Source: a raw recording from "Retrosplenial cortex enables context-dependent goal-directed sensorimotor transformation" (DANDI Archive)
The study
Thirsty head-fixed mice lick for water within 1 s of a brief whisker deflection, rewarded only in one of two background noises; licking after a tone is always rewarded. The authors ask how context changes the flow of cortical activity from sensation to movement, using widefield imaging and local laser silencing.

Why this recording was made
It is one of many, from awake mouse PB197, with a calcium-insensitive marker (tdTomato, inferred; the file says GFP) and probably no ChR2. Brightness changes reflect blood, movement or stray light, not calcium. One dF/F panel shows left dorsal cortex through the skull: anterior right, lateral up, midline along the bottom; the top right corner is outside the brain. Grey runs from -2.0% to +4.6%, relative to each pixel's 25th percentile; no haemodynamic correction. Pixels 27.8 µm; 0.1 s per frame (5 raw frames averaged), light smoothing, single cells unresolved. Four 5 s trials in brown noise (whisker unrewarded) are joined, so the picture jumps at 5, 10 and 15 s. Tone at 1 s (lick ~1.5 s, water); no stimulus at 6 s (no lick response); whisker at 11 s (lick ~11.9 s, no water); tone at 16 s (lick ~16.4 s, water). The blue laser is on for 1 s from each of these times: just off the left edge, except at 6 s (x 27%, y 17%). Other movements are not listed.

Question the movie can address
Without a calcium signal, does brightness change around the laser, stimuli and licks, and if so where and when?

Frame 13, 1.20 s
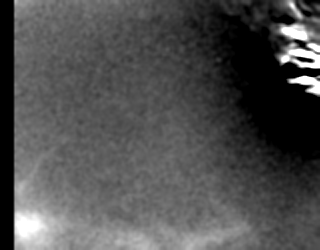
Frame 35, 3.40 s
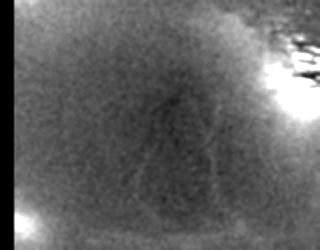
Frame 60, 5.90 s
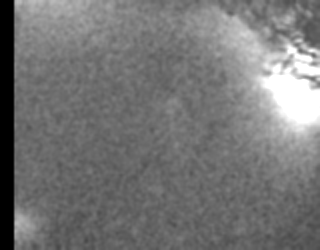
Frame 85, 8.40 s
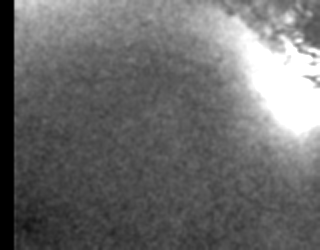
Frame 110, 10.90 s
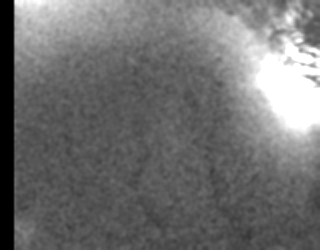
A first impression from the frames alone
Frontal darkness lasts about 2 s when water follows the lick but only about 0.4 s when it does not. Frames: in both rewarded tone trials frontal cortex darkens before the lick and stays mostly dark, with brief breaks, until it flips to a glow about 2 s after the lick (by 3.4 s and 18.5 s). After the unrewarded whisker-trial lick it flips within about 0.4 s (12.3 s). Inference: the duration probably follows the drinking or licking bout, because the swings are too fast for vessels and the streaks rearrange with them. In a calcium recording this would look like reward-dependent frontal suppression, which matters directly for a context-reward study. Only three licks are compared, and cue type differs as well as reward.

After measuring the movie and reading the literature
Frontal shadow lasts longer on water-rewarded licks
In two mice whose marker does not report neuronal activity, the front edge of the brain image stayed dark longer around four licks that brought water than around four that did not, probably because of movement, although how long the mice licked was not measured.

First, what could not be tested: no lick counts or jaw traces were available, so whether the dark state follows the drinking bout is unproven. A stand-in, the duration of texture movement outside the brain, agreed in the main movie (3.4 and 3.4 s v 2.1 s) but did not separate outcomes over all eight licks.

The mouse carries a red protein that does not report calcium (line inferred), so this is not a neuronal calcium signal. The first reader's timing is right. Just inside the anterior edge, tissue is dark for 2.2 and 2.1 s around the two rewarded licks and 0.7 s around the unrewarded one, ending 1.8, 2.0 and 0.4 s after the lick. Darkness begins before the lick, and so before water. It is an edge phenomenon: at the ALM point none of five definitions separates the outcomes.

With clip-scale thresholds the order repeats in 4 rewarded v 4 unrewarded licks from two mice, with no overlap at the edge (at zero, 2.1-3.6 v 0.7-1.35 s). The other mouse shows it within one movie. With a threshold 1% below each trial's own pre-stimulus level the pooled groups overlap (lowest rewarded 2.2, highest unrewarded 2.3 s), though the main movie keeps its order. One rewarded whisker lick had the longest darkness, which argues against cue type. The state is not unique to listed licks: it lasts up to 3.3 s without one. The clip baseline and clipping limit depth, not the fast timing.

Movement is the best explanation. Fine texture outside the brain predicts frontal brightness in held-out lick trials (r 0.85-0.94) and in four other movies (0.63-0.97), and does not predict barrel cortex consistently. It fails in the quiet no-lick trial (-0.52), and one movie shows no extra texture change at large jumps. The synchronous zone is a crescent along the edge. Midline regions tend to change in the opposite direction, so tissue shift, shadow and displaced venous blood remain open; the first reader's dismissal of vessels covers slow dilation only.

The passages and captions read in the source paper show tdTomato controls for sensory responses and focus on the first 120 ms, mostly before jaw opening; they do not describe this state, and its early-window claim is little threatened. The nearest paper opened names licking and chewing as strong causes of brain movement. What is left as new is modest: a frontal-edge dark state whose length orders with water in eight licks. Full traces with bouts matched for length would decide.

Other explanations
1. Blood displaced by the same movement (about 30% as optical mechanism; compatible with the best explanation). For: midline and posterior corner tend to brighten as the front darkens (frame-change r -0.23 to -0.54 in 3 of 3 lick trials), along vessel-like lines. Against: texture outside the brain changes too. Slow neurovascular dilation is too slow for 0.1 s flips (established knowledge).
2. Reward as such, for example arousal or a reward-linked vascular response (about 12%). For: 4 v 4 ordering with clip-scale thresholds, and texture movement does not separate the groups. Against: onset before water; up to 3.3 s dark with no listed lick.
3. Chance, few selected clips, or choice of baseline (about 25%). For: overlap at the pre-stimulus -1% threshold, 4 licks per group, 2 mice. Against: same order in main and in other2, the two movies that hold both outcomes, for clip-scale thresholds.
4. Cue type (under 5%): one rewarded whisker lick (other6) gives the longest, 3.5 s; 3 unrewarded whisker licks give 0.7-1.2 s. One case only.
5. Laser (under 3%): same off-brain site in all three main lick trials; other4 has no listed laser and shows the same states.
6. Neuronal suppression (under 2%): no calcium indicator.

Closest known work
Nearest opened: PMC12119086 (passages), GFP control imaging, which names locomotion onset, chewing and licking as strongest drivers of brain movement and shows large non-calcium changes. Same: licking-linked contamination. Left as new: a dark state at the frontal edge whose duration orders with water delivery in 4 v 4 licks.
PMC8285666 (opened, passages; whisker-to-lick mice with tdTomato controls): some positive intrinsic signals in midline and frontal regions, smaller than with RCaMP. Differs: frontal sign is positive; delayed task; no duration against reward in passages read.
PMC13313688 (opened, passages): source; controls shown, this not mentioned.
PMC11422591 (opened, passages): dopamine sensor signals differ between rewarded and unrewarded licking; other signal and site.
Not opened, search openings only: PMC5605559 (temporal muscle clenching contaminates optical imaging in people); PMC4375994 and PMC4620145 (rats lick more persistently for richer sucrose; bout duration as palatability measure); PMC8802326 (fidgeting drives haemodynamic signals).

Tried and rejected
Lick-count or jaw test: could not be run. Stand-in test, duration of texture movement outside the brain: for the idea in main, not in the pooled 4 v 4. Pre-stimulus baseline: order kept in main, groups overlap when pooled at -1%. ALM as location: rejected, 0 of 5 definitions separate. Cue type: argued against by one rewarded whisker lick. Laser timing and trial joins: rejected. First texture test used raw brightness outside the brain (r 0.98-0.995); discarded as too close to the measured box, replaced by high-pass texture. Lick specificity: rejected. An earlier rank p-value was dropped because licks are few, nested in two mice and from selected clips. Literature searches found no report of outcome-dependent duration.

